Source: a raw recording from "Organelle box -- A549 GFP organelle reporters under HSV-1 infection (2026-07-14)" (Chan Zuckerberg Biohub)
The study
Live A549 human lung adenocarcinoma cells, each well carrying one GFP-tagged organelle marker, were left uninfected or infected with mCherry-tagged herpes simplex virus 1 (HSV-1) at MOI 3 and imaged on a spinning-disk confocal.

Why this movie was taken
It is one of 32 infected fields (wells C5, D5) filmed with this marker, alongside 18 uninfected control fields (A5, B5), as part of a systematic collection; it was not chosen for what it shows. Four panels of one field: top left, GFP-tagged PNPLA2, a marker for lipid droplets (the archive's maximum projection, which may not span the cells' whole depth); top right, label-free phase, one plane; bottom left, the virus's mCherry, which reports infected cells, one plane; bottom right, Hoechst (DNA), one plane. Six frames, at 0, 3, 6, 9, 12 and 15 h after virus was added; 0.351 µm per pixel. Cells can move, divide or detach unseen between frames. Fluorescence has fixed contrast with gamma 0.7, and the brightest parts can saturate. Bleaching, drift and focus are not corrected.

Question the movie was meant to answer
Do the PNPLA2 signal, cell shape, nuclear DNA stain and viral mCherry change over 15 h after HSV-1 is added, and if so when and in which cells?

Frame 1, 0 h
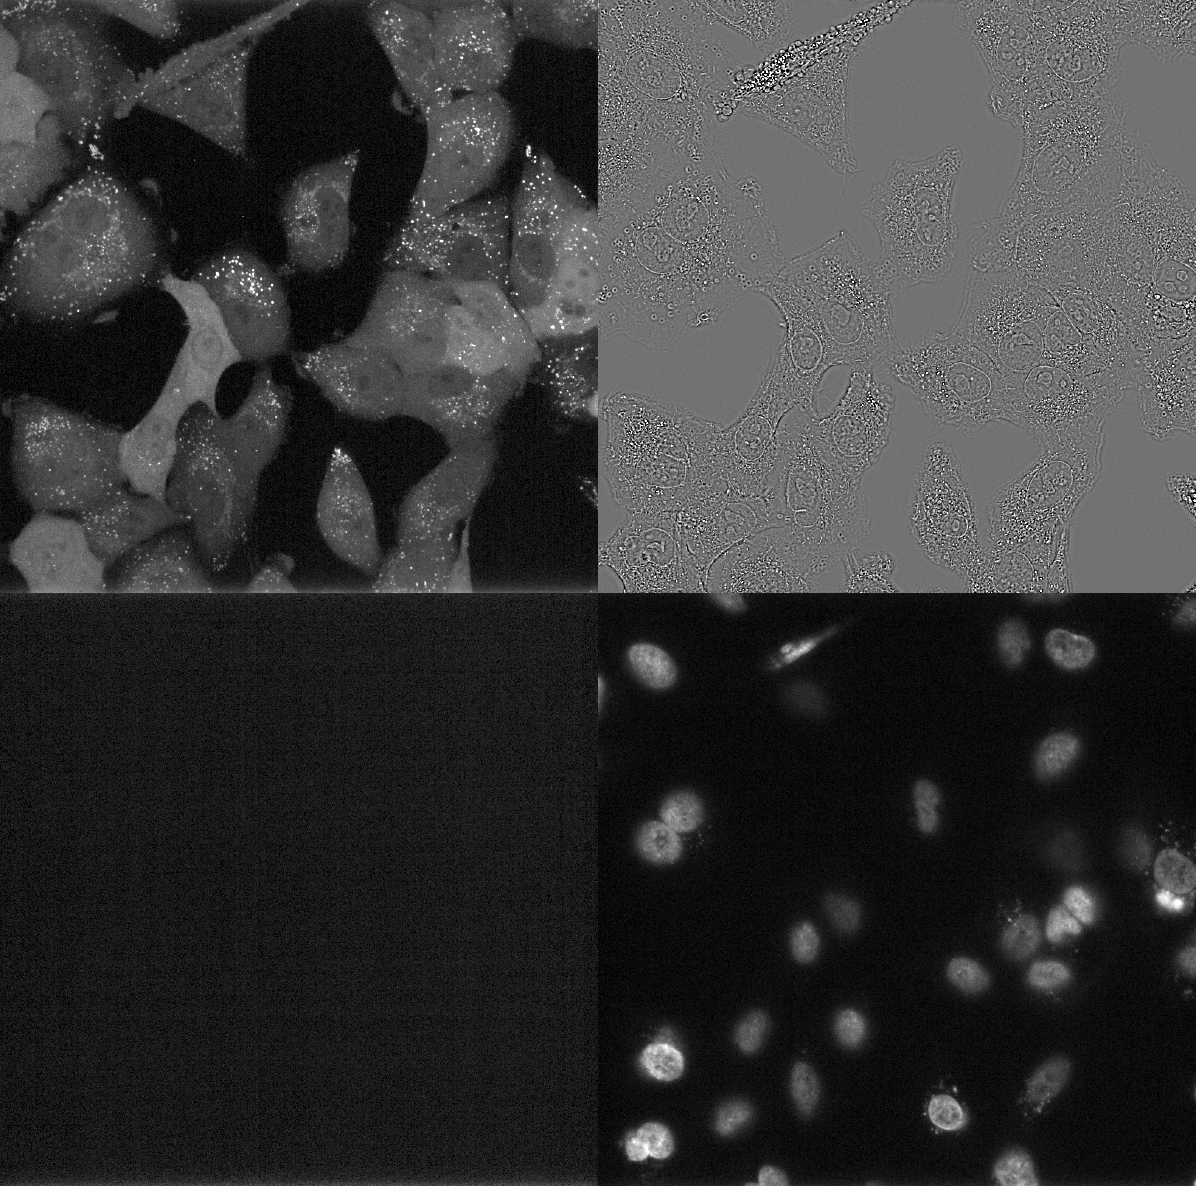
These A549 cells, a lung adenocarcinoma line with features of alveolar type II epithelium, store neutral lipid in droplets. PNPLA2 (ATGL) is the lipase that starts droplet breakdown: it moves from cytosol and ER onto the droplet surface and cuts the first fatty acid from triglyceride, feeding mitochondria and membrane synthesis. The tag therefore reports where the enzyme sits, not how fast it works.

HSV-1 is known to deliver its DNA to the nucleus, express genes in a cascade, replicate there and push host chromatin toward the nuclear edge, commonly rounding the cell. At MOI 3, about 95% of cells should receive virus if uptake is random. The experiment asks whether lipase distribution changes along the way.

At 0 h no cell shows mCherry above background, as expected before viral gene expression. Most cells are spread and adherent, with oval, textured nuclei. PNPLA2 marks discrete puncta, scattered, perinuclear or clustered at one cell end, over a diffuse pool. Cells differ widely: one elongated cell is bright and diffuse with few puncta, probably from higher expression exceeding available droplet surface. A thin, granular cell with a condensed, stretched nucleus already looks unhealthy, as do a few very bright nuclei, so later damage cannot all be attributed to virus.

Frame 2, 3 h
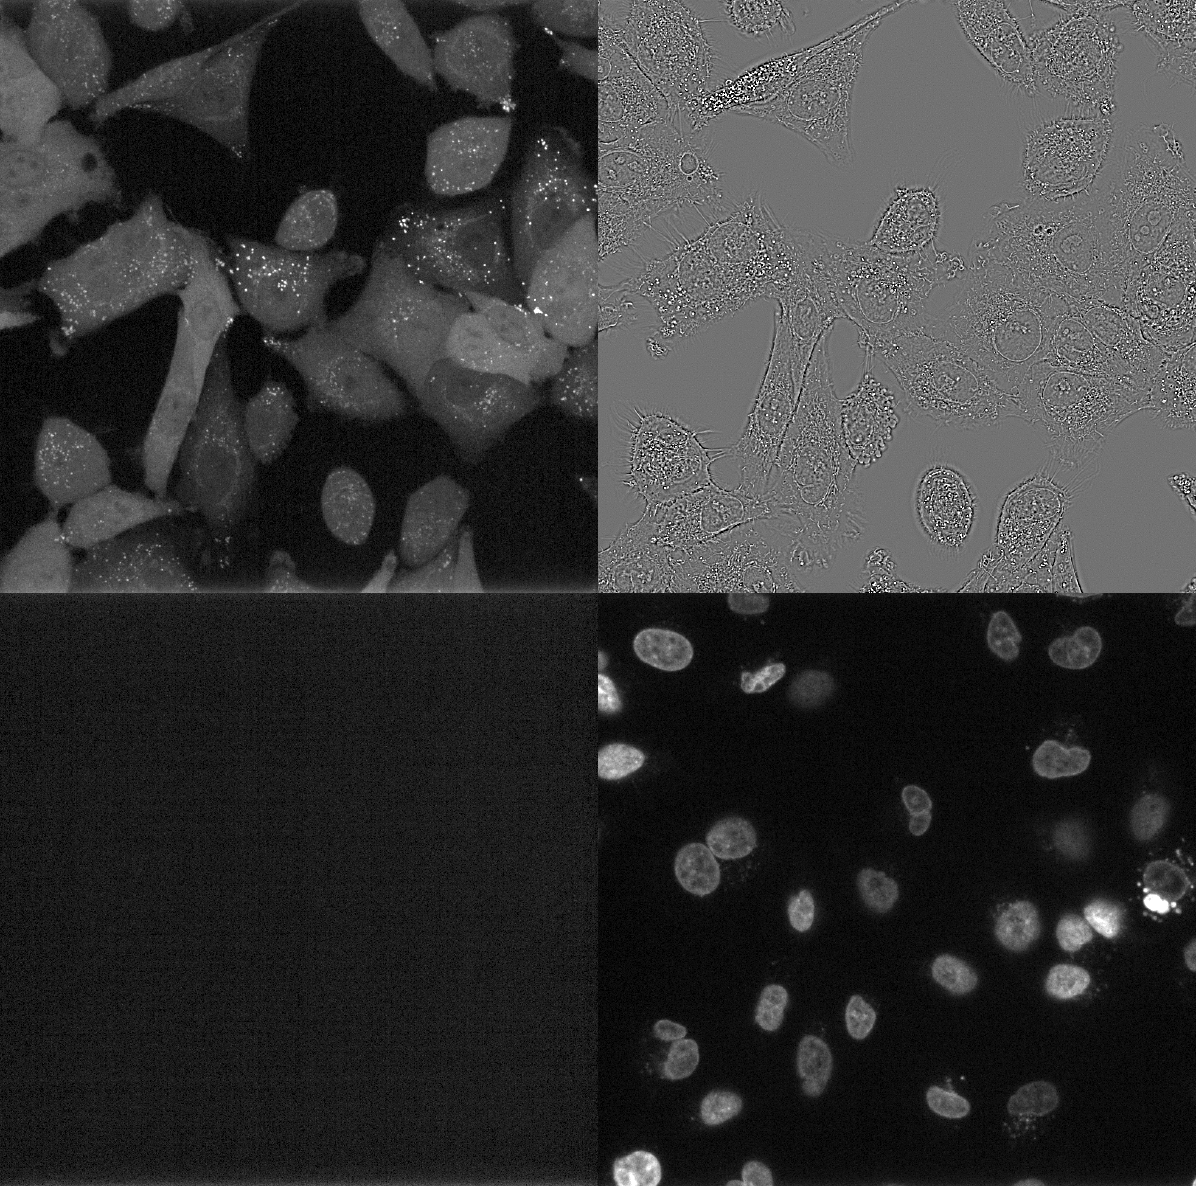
Some cells are pulling in and loosening from their neighbours before any visible viral mCherry, which is still at background. The spindle-shaped cell is now a compact oval, a cell in the upper right has separated from those below it, and others trail thin retraction fibres, showing that their edges withdrew while adhesions still held. Neighbouring cells remain flat, so the response is uneven.

In other HSV-1 infections, tegument proteins and immediate-early genes act within these hours, so early cytoskeletal change is plausible. Ordinary migration or imaging stress is a weaker explanation: three uninfected fields spread further over the same three hours, whereas this field and two other infected ones lost covered area. That ties the contraction to adding virus, not to any particular viral protein.

PNPLA2 puncta become fewer or dimmer in several cells, including the former spindle cell, and fall by about a third across the field; uninfected fields keep theirs to within about 10% although their diffuse signal also dims. Bleaching alone therefore does not explain the loss. Lipase leaving droplets, droplet loss, or puncta merging and being masked as cells thicken could. Several nuclei are lobed or indented, perhaps from contraction, but their crisper rims and chromatin foci partly reflect better focus and do not establish viral chromatin displacement.

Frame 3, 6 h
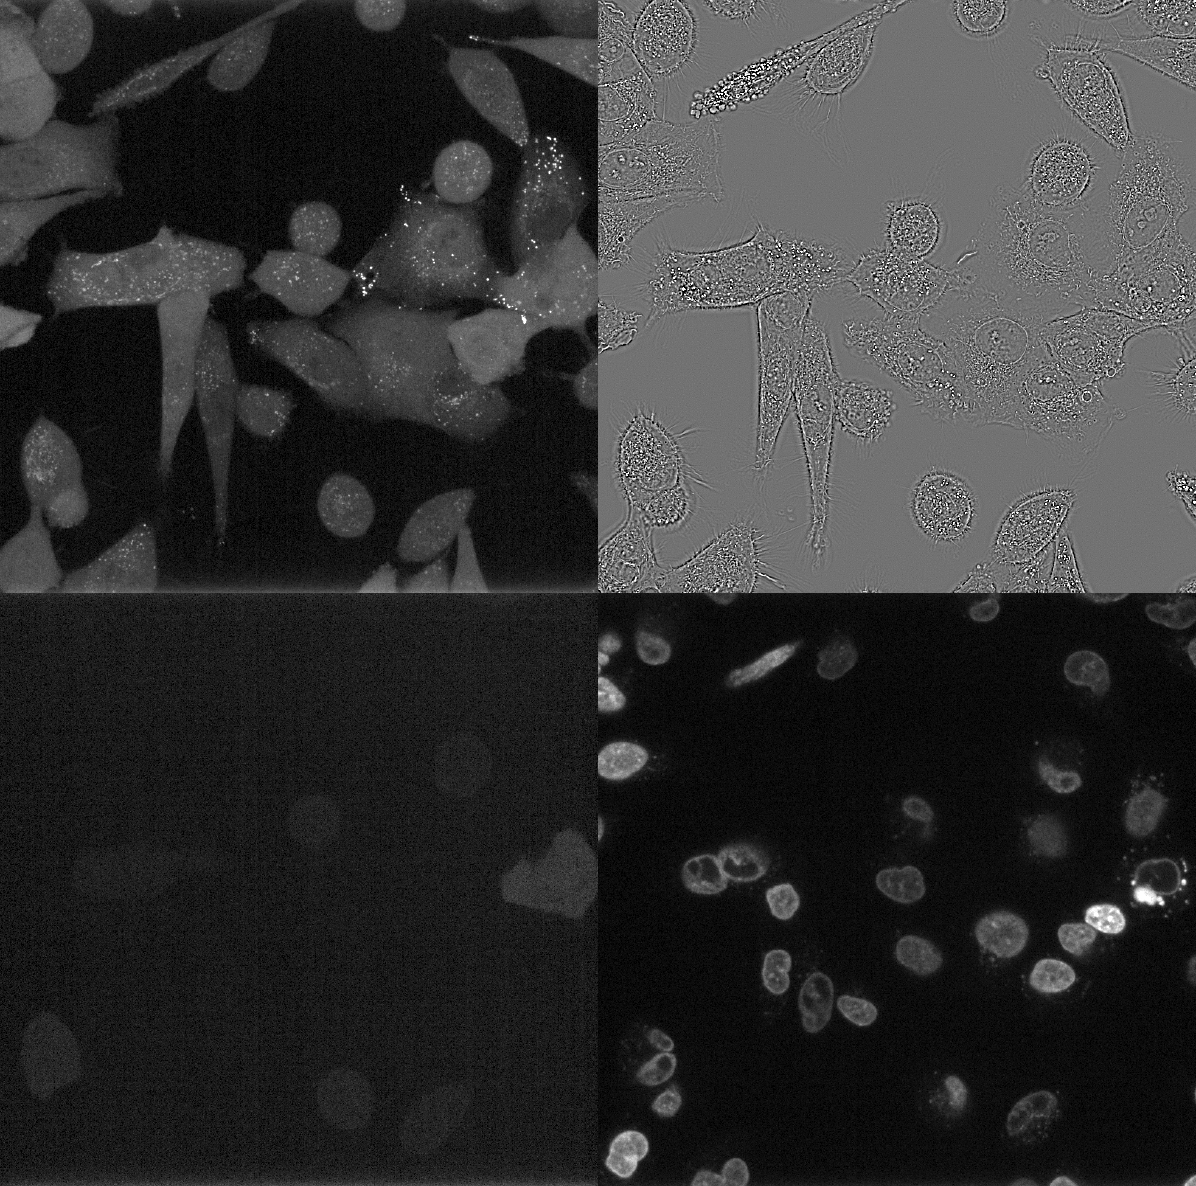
Viral gene expression is now visible: about seven cells show cell-wide mCherry, strongest in one at the right edge. Several positives, including the cells now nearly spherical, were already compact at 3 h, which strengthens the link between early contraction and infection. The match is imperfect: a binucleate positive cell stays elongated and attached, and other cells have narrowed or withdrawn without visible mCherry, perhaps because they are earlier in infection.

Chromatin is being cleared from the nuclear interior. Both nuclei of the binucleate cell, and that of a positive cell near the bottom, now have dark compartments and bright rims; the strongest mCherry cell has a nearly ring-like nucleus. The dimmer of two adjacent spindle cells has similar dark compartments with at most a trace of mCherry, so nuclear remodelling can run ahead of a readable reporter. This probably reflects growing viral replication compartments, though no viral DNA is labelled; elsewhere they coalesce from about 4 h in Vero cells but after 7.5 h in B cells (PMC6832731).

PNPLA2 puncta become smaller and dimmer in the upper-right cell that rounds up, but also in a contracting central cell without clear mCherry. Flat mCherry-negative neighbours keep bright puncta, so uniform bleaching alone is unlikely, but lipase release and droplet loss remain indistinguishable.

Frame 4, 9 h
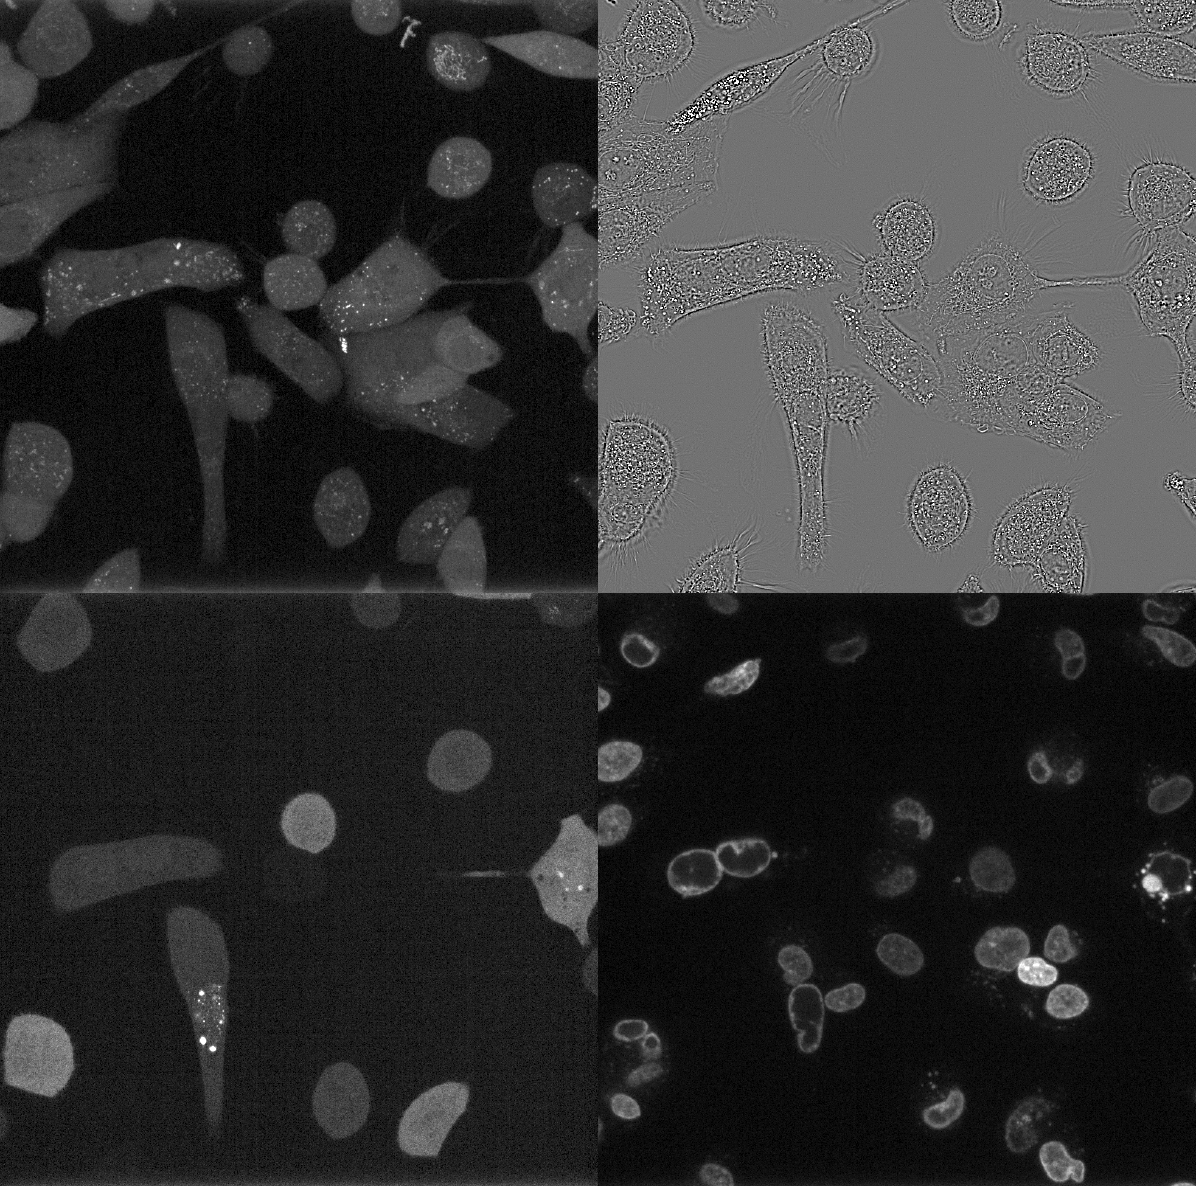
Infection has moved into strong viral gene expression: mCherry brightens in the earlier positives and appears in others, reaching about fifteen cells, counting those cut by the field edge. The central cell that was contracting without clear mCherry is now round and faintly positive, supporting the idea that contraction can precede detectable reporter. Other cells, including the puncta-rich one near the right edge, have rounded while still negative. A flat central-right cell has also pulled back, leaving retraction fibres and a thin process to the mCherry-positive right-edge cell it touched at 6 h; the process is probably a tether drawn out as they parted.

The binucleate cell's nuclei are nearly cleared, with chromatin confined to rims, consistent with expanding replication compartments. Two adjacent spindle cells now appear as one mCherry-positive body holding two nuclei, with uniform, intermediate diffuse PNPLA2. Fusion is possible, but the brighter spindle held two nuclei at 6 h, so one of three is no longer in view; overlap or loss of a cell is not excluded. Bright mCherry foci there, in and along the larger cleared nucleus, and in the right-edge cell's nucleus may be accumulated viral protein.

PNPLA2 is not simply leaving droplets: several positive cells have fewer but coarser puncta, suggesting droplet clustering or growth, whereas the newly rounded cells near the centre and right edge lose their brightest ones.

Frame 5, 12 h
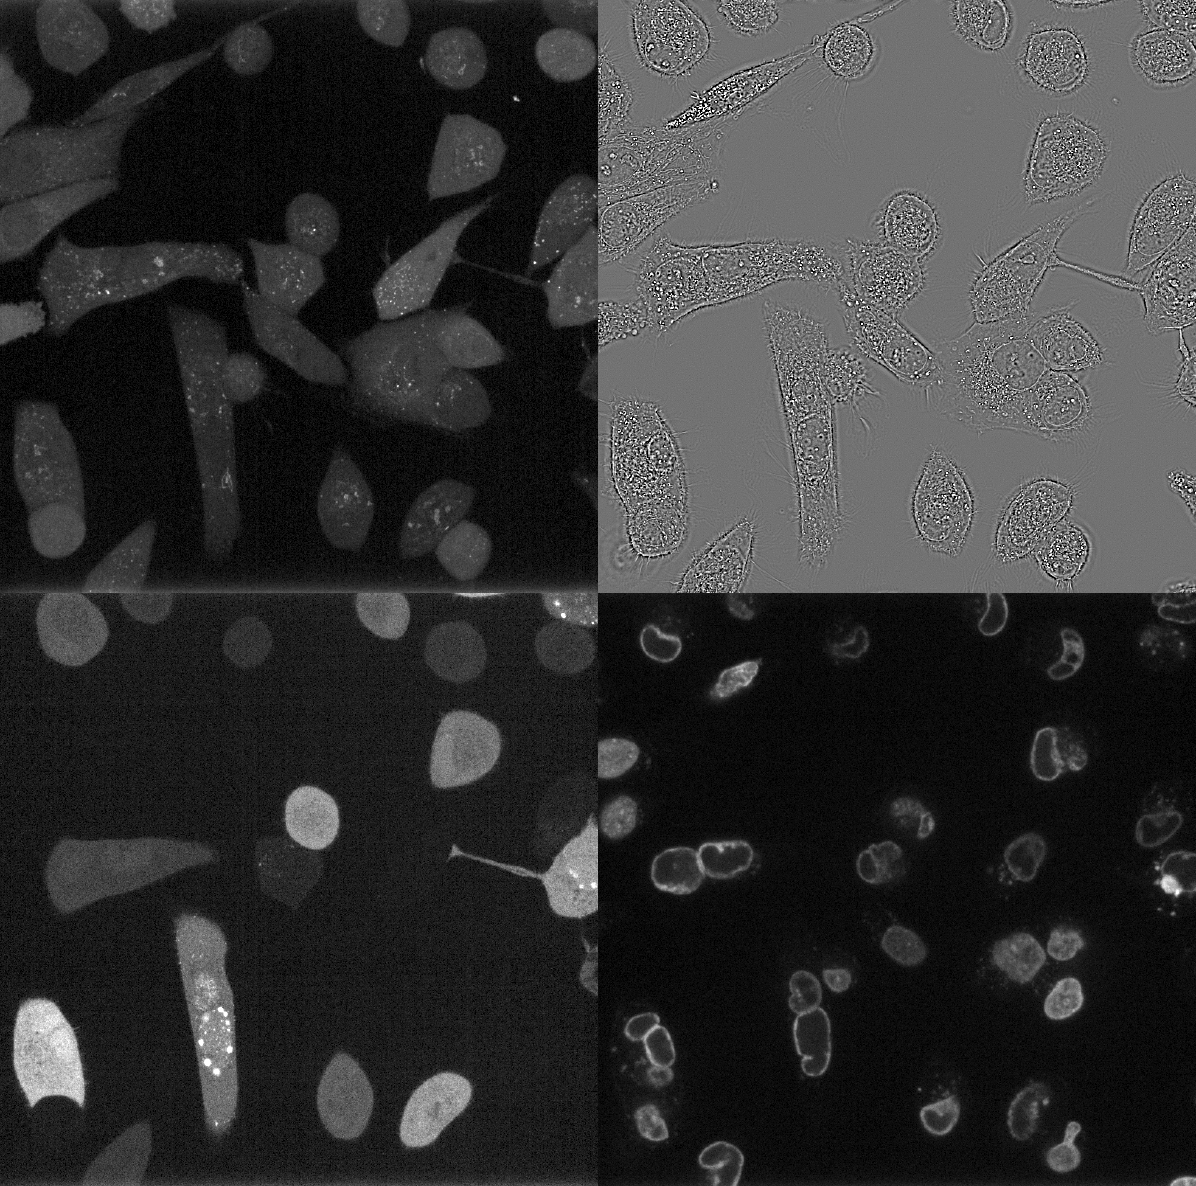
The infection is spreading and maturing: mCherry brightens in most earlier positives and appears in more cells, reaching roughly twenty. Many nuclei are now thin chromatin shells around dark interiors, consistent with continued growth of replication compartments. In the two-nucleus spindle body, the bright mCherry foci overlie the larger cleared nucleus, mostly along its border, with finer speckles over the other. The tagged protein is probably accumulating in the nucleus, but its identity is not given. Tagged HSV-1 capsid protein VP26 can form nuclear aggregates that often lack capsids (PMC3432071), so foci need not be assembly sites.

Rounding is not a one-way step. The upper-right, central and several lower positives have become angular or elongated again, suggesting partial re-spreading. Meanwhile the central-right cell, already retracting at 9 h, shrinks to a narrow spindle of roughly half its footprint. Only now does it carry a trace of mCherry, and its nucleus is already hollowing. The formerly rounded puncta-rich cell at the right edge is similar, with a ring-like nucleus and faint mCherry. In both, contraction came before the reporter.

The central-right cell loses its brightest PNPLA2 puncta as its diffuse signal rises, perhaps through lipase release or simply thickening. Re-spread positives instead carry irregular perinuclear clumps, supporting droplet clustering. Flat upper-left cells remain reporter-negative.

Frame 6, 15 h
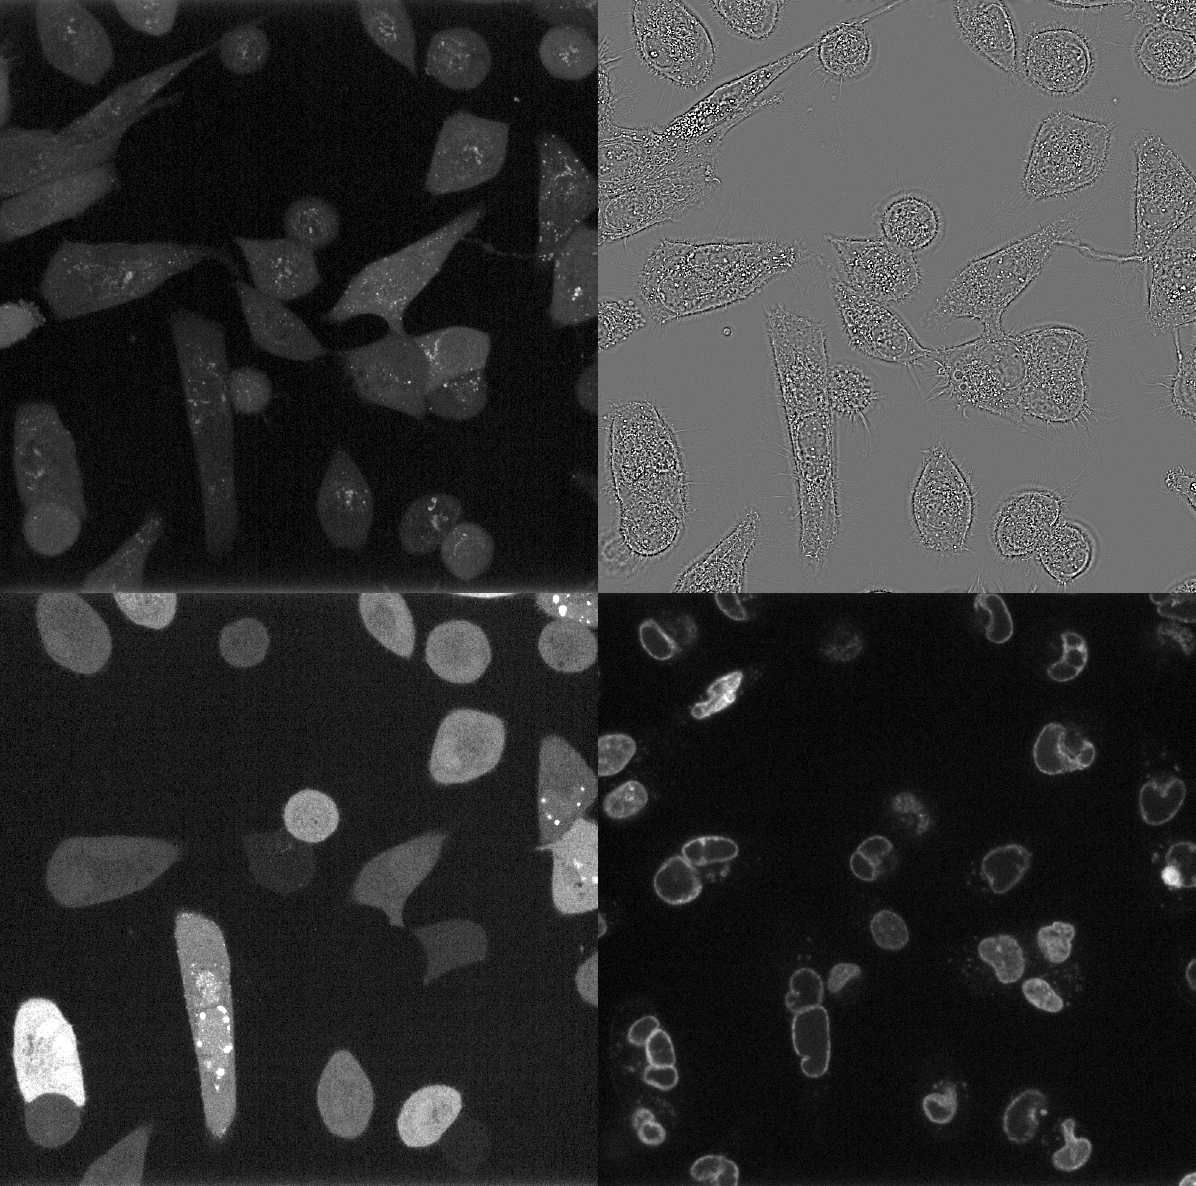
Infection now occupies most of the field, with about two dozen mCherry-positive cells. The central-right cell, only a trace at 12 h, is now strongly positive, its nucleus more rim-bright; because its contraction began while mCherry was still at background, it strengthens the case that contraction can precede the reporter. It has partly re-spread, as has the formerly rounded right-edge cell. The process between it and its older infected neighbour persists, but most of it no longer shows mCherry in the imaged plane. New mCherry appears in one cell of the cluster below and, dimly, in a round cell beside a bright lower one; another round cell, faint at 12 h, has brightened. These are probably late-expressing; one time course cannot separate slow first infections from secondary spread.

PNPLA2 is being gathered in some cells, while the number of puncta across the field hardly changes. As the binucleate cell draws in one end, its many scattered puncta give way to a perinuclear clump, and other positives show clumps or chains. Droplet clustering is likely, perhaps through cytoskeletal reorganization, but lipase activity remains unknown.

In the two-nucleus body and a newly bright right-edge cell, mCherry foci mostly line the nuclear border. Flat upper-left cells stay negative with textured nuclei, as do two members of the central-right cluster, so susceptibility or timing still differs between neighbours.

